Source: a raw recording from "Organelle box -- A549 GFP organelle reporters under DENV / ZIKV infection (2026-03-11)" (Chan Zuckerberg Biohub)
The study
Live A549 human lung adenocarcinoma cells, each well carrying one GFP-tagged organelle marker, were imaged in 3D every 6 h on a spinning-disk confocal, either uninfected (two replicate wells) or infected with Dengue or Zika virus. The archive says only that filming began a few hours after virus was added to the infected wells, and gives no dose.

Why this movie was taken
It is one field of an uninfected control well (B6), for comparison with infected fields of the same marker; it was not chosen for what it shows. Left: GFP-tagged GOLGA2, a Golgi apparatus marker, as a maximum projection that may not span the cells' whole depth, reduced in size, gamma 0.7, fixed contrast; the brightest parts can saturate. Right: label-free phase of the same field, one plane, reconstructed from brightfield. Scale 0.353 µm per pixel. Only 4 frames, at 0, 6, 12 and 18 h after the first, so cells can move, divide or detach unseen between frames. There is no correction for bleaching, drift or focus. Virtual-stain channels are not shown. Fields of one well may overlap and are not independent replicates.

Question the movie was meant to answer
In uninfected cells, what do the GOLGA2 signal and the cells look like over 18 h, and does anything change?

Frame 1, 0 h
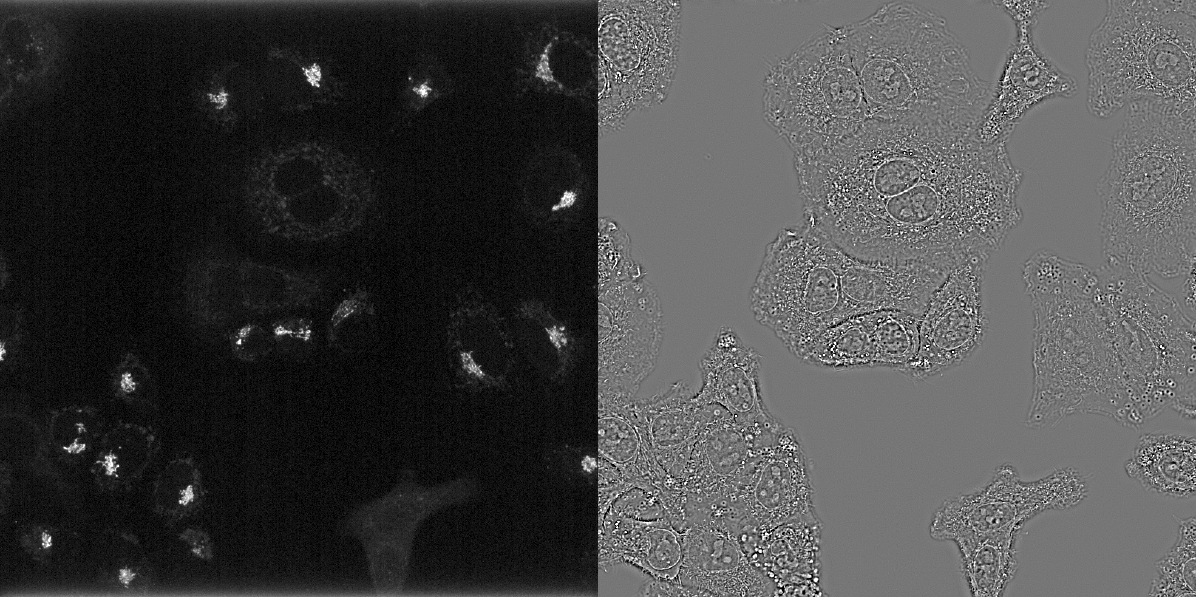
These A549 lung carcinoma cells carry GFP on GOLGA2 (GM130), a matrix protein on the cis face of the Golgi, where cargo arrives from the ER. In other mammalian cells GM130 helps tether incoming vesicles and link stacks into a ribbon, which dynein gathers along microtubules near the centrosome; the ribbon normally breaks up in mitosis and reassembles afterward. With no virus here, the series asks how much Golgi shape and cell state vary on their own over 18 h, the baseline for judging flavivirus effects.

At the start most labelled cells hold an interphase-like Golgi: GOLGA2 is concentrated in one compact, lumpy patch beside the nucleus, in places stretched along its edge, with only faint signal elsewhere. The cells are spread and attached in islands with open substrate between them, nucleoli are visible in many nuclei, and no cell is clearly rounded for division.

The population is already uneven. A large cell with two closely apposed nuclei, perhaps from failed cytokinesis, has only dim, mesh-like signal around them. A branched shape in a gap holds two separate nuclei with a faint line between them, so it is probably two joined cells; both glow diffusely, with a few tiny spots but no Golgi patch. Low or mislocalised tag, autofluorescence or a truly dispersed Golgi could explain these; one frame cannot decide.

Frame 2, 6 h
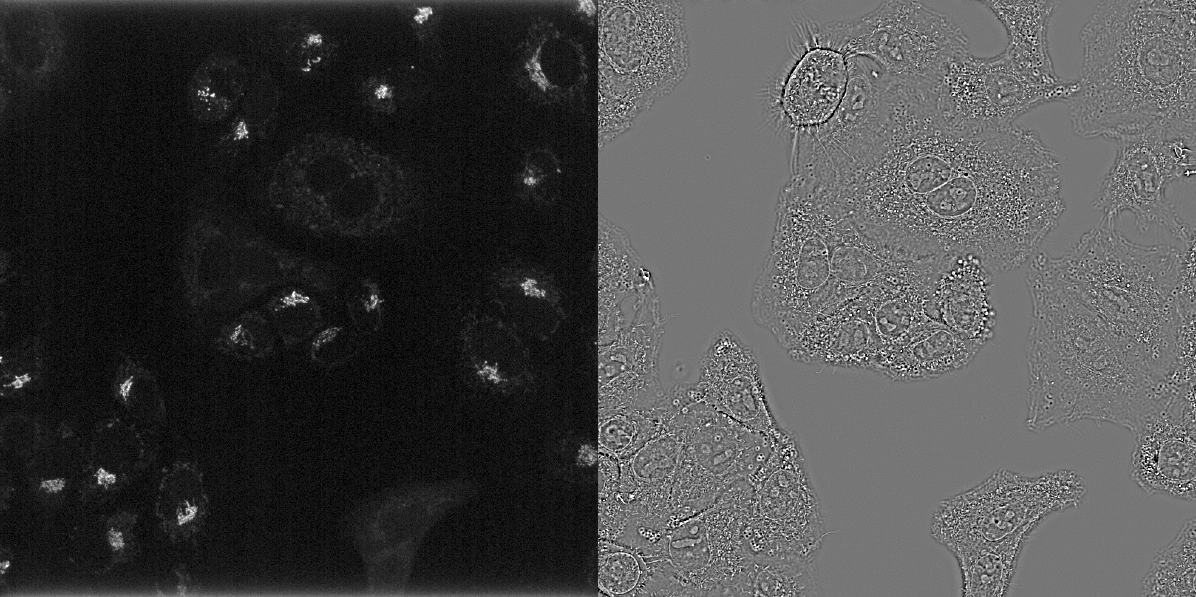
One cell in the upper island is probably in mitosis. It has rounded to about 19 by 24 µm, leaving spiky retraction fibres on the substrate, and its GOLGA2 is scattered as separate spots with a denser cluster remaining to one side. In other mammalian cells, CDK1 phosphorylates GM130, which favours importin-α binding in place of the tether p115 as the Golgi is dismantled (PMC6754406). Chromosomes are not clearly resolved here, and detaching interphase cells also leave retraction fibres (PMC10165398), but paired, plainly dividing cells in other uninfected fields of this experiment show the same spots.

Other divisions have probably finished unseen. Where two flat cells lay at the top of this island, two flat cells now accompany the rounded one; one of them holds its GOLGA2 as a patch plus a string of fragments about 8 µm away, so even a flat cell with nucleoli can have a split Golgi. The three small cells along the lower edge are now four, each with a patch beside its nucleus. Migration could also explain either extra cell.

Elsewhere the interphase Golgi stays compact but changes outline and position around the nucleus as cells move. The large binucleate cell keeps both nuclei and its dim mesh, which argues against brief mitotic dispersal there. The branched pair still lacks patches, and a line of signal now marks the boundary between its two cells. Uninfected cells can therefore show scattered GOLGA2 without any virus.

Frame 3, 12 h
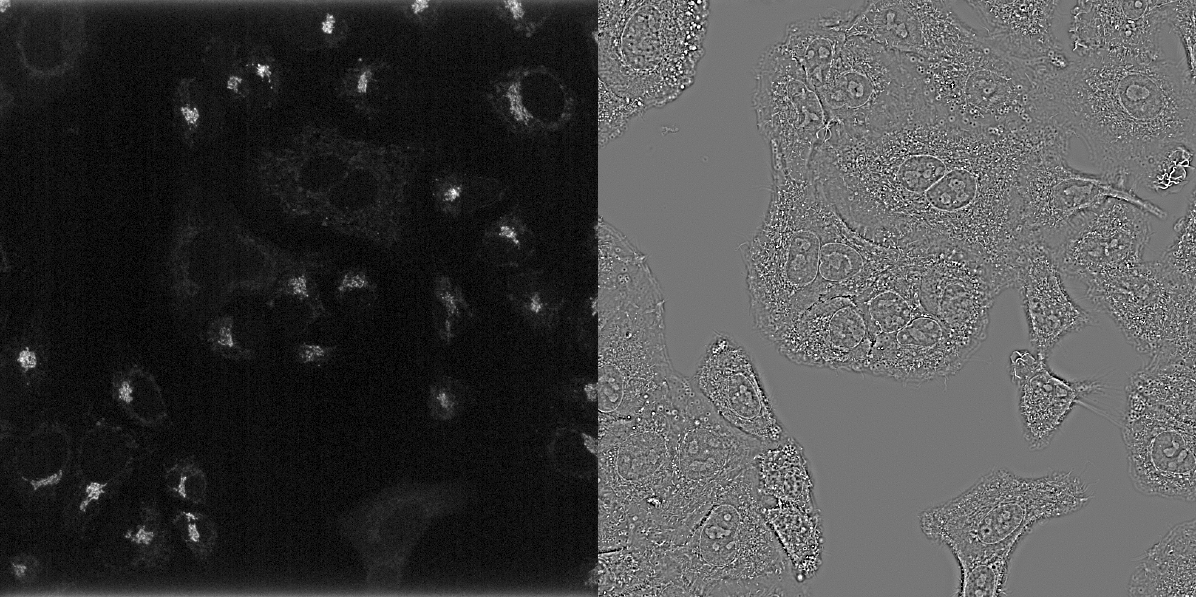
The cell that rounded up by 6 h has probably divided and its daughters respread. No rounded cell remains there; flat cells with nucleoli occupy the site, and that part of the upper island holds about one more compact GOLGA2 patch than before. This supports mitosis over detachment or stress and fits reversible scattering, with the ribbon rebuilt once CDK1 activity falls, although the exit itself went unseen. A second division is likely at the edge of the lower-left island, where two small, granular cells sit side by side, each with its own patch, where one flat cell with one patch lay at 6 h.

A third division is likely on the right. Two small, narrow cells joined by a thin bridge, one with trailing retraction fibres, now stand on ground that one broad flat cell covered at 6 h, and bare substrate has opened beside them. Each holds about 40% of the GOLGA2 patch signal that cell had, as expected if the Golgi was shared between daughters, though lineage was not followed. One of them has its Golgi drawn out lengthwise over about 16 µm, probably following the cell's elongation or still being gathered after division. Altogether five patches stand where three did among these cells, and the upper island now touches them.

The four lower-edge cells keep juxtanuclear patches, now somewhat more granular, perhaps partly from focus. The binucleate cell's dim mesh and the branched pair's diffuse signal persist, so neither is a passing mitotic state.

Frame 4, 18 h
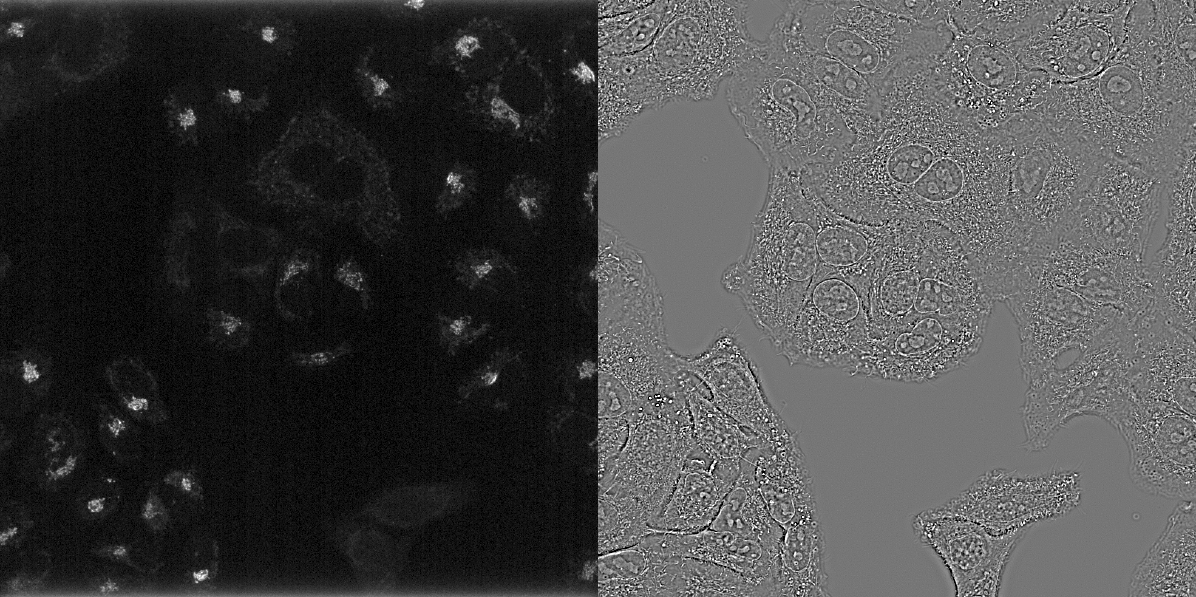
The uninfected cells are still spreading and crowding into continuous sheets without any general loss of Golgi organisation. The upper island has joined the cells at the upper left, and the narrow cells on the right have flattened into a sheet that re-covers the bare ground around them. Every Golgi among the cells there is now compact, about 6 to 10 µm long, so whichever cell held the drawn-out one has probably gathered it again; stretching was probably a reversible response to cell shape or a late stage of reassembly.

The lower-left island has gained about three GOLGA2 patches, and division probably accounts for much of this. Where two large flat cells lay inside it, there are now two pairs of small, angular cells with smaller patches; the patches in each pair together hold about 80 to 90% of the signal of the single earlier patch, as expected if a Golgi was shared out. Arrivals from outside are not excluded, and no mitotic rounding is visible now. The two small granular cells at its edge have flattened, each keeping its own patch.

The four lower-edge cells keep their Golgi, one now a thin band.

The binucleate cell retains its dim mesh. The two patchless cells of the branched pair, already two at the start, are now separated by a sharp border and remain diffuse. Persistent weak or diffuse signal and transient scattering thus belong to the uninfected baseline, in which most Golgi stay compact and juxtanuclear.

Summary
GOLGA2 marks the cis-Golgi, which in other mammalian cells is held as a ribbon near the centrosome by tethering proteins and dynein, then dismantled and rebuilt around mitosis. At 0 h most labelled A549 cells carried one compact juxtanuclear patch. At 6 h a rounded cell with retraction fibres had scattered GOLGA2 spots; by 12 h flat cells with compact patches occupied its site, so it had probably divided and rebuilt its Golgi. Several other divisions were probably missed between frames, on the right and in the lower-left island, where pairs of small cells replaced single flat ones and each pair held roughly the patch signal of the one before. By 18 h the islands had spread and partly merged, and visible patches had risen from about 20 to a little over 30, through division and possibly immigration. Patches moved and changed outline as cells crowded, but generally stayed beside nuclei. Throughout, a large binucleate cell kept a dim mesh and a branched pair of cells kept diffuse signal, so neither pattern was a brief mitotic state.

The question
The movie answers this partly. All four frames show that most uninfected cells keep compact, juxtanuclear GOLGA2 while the population becomes denser, with no general Golgi dispersal. What changes is cell number, contact and patch shape: the 6 and 12 h frames support transient scattering around mitosis, and the 12 and 18 h frames show drawn-out and thinner forms. The median patch holds about half the signal at 12 and 18 h that it held at 0 h, yet the total over the field stays within about 10%, which fits Golgi being shared among more cells. A large cell that stays recognisable also dims by about a quarter, so bleaching or focus probably contributes, and saturation hides some of the early signal. One field with 6 h gaps cannot give division rates, establish lineages or define the baseline for the well, and without infected fields it shows no viral effect.

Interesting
1. The large binucleate cell keeps its dim mesh for 18 h, and a neighbouring region with paired nuclei is also dim. Two nuclei alone do not explain it, because binucleate cells in other uninfected fields, from this well and another, hold bright, compact Golgi. Less tag is the simpler reading, though a dispersed Golgi in these particular cells is not excluded. Staining endogenous GM130 and a trans-Golgi marker, with DNA content, would test this.

2. The branched pair is two patchless cells from the first frame, and both stay diffuse. Another field of this well contains a cluster of patchless neighbours, which suggests an inherited state such as lost or silenced tag, with autofluorescence or free tag giving the glow. Unlabelled controls, GM130 antibody and sorting of dim cells for regrowth would help.

3. A narrow, probably newborn cell's Golgi was lengthened at 12 h, while every Golgi in that group was compact at 18 h. Golgi shape may follow cell shape reversibly, or the ribbon may still have been reassembling; confidence is low because identity is uncertain. Micropatterned substrates with frequent imaging and microtubule or dynein inhibition could separate these.

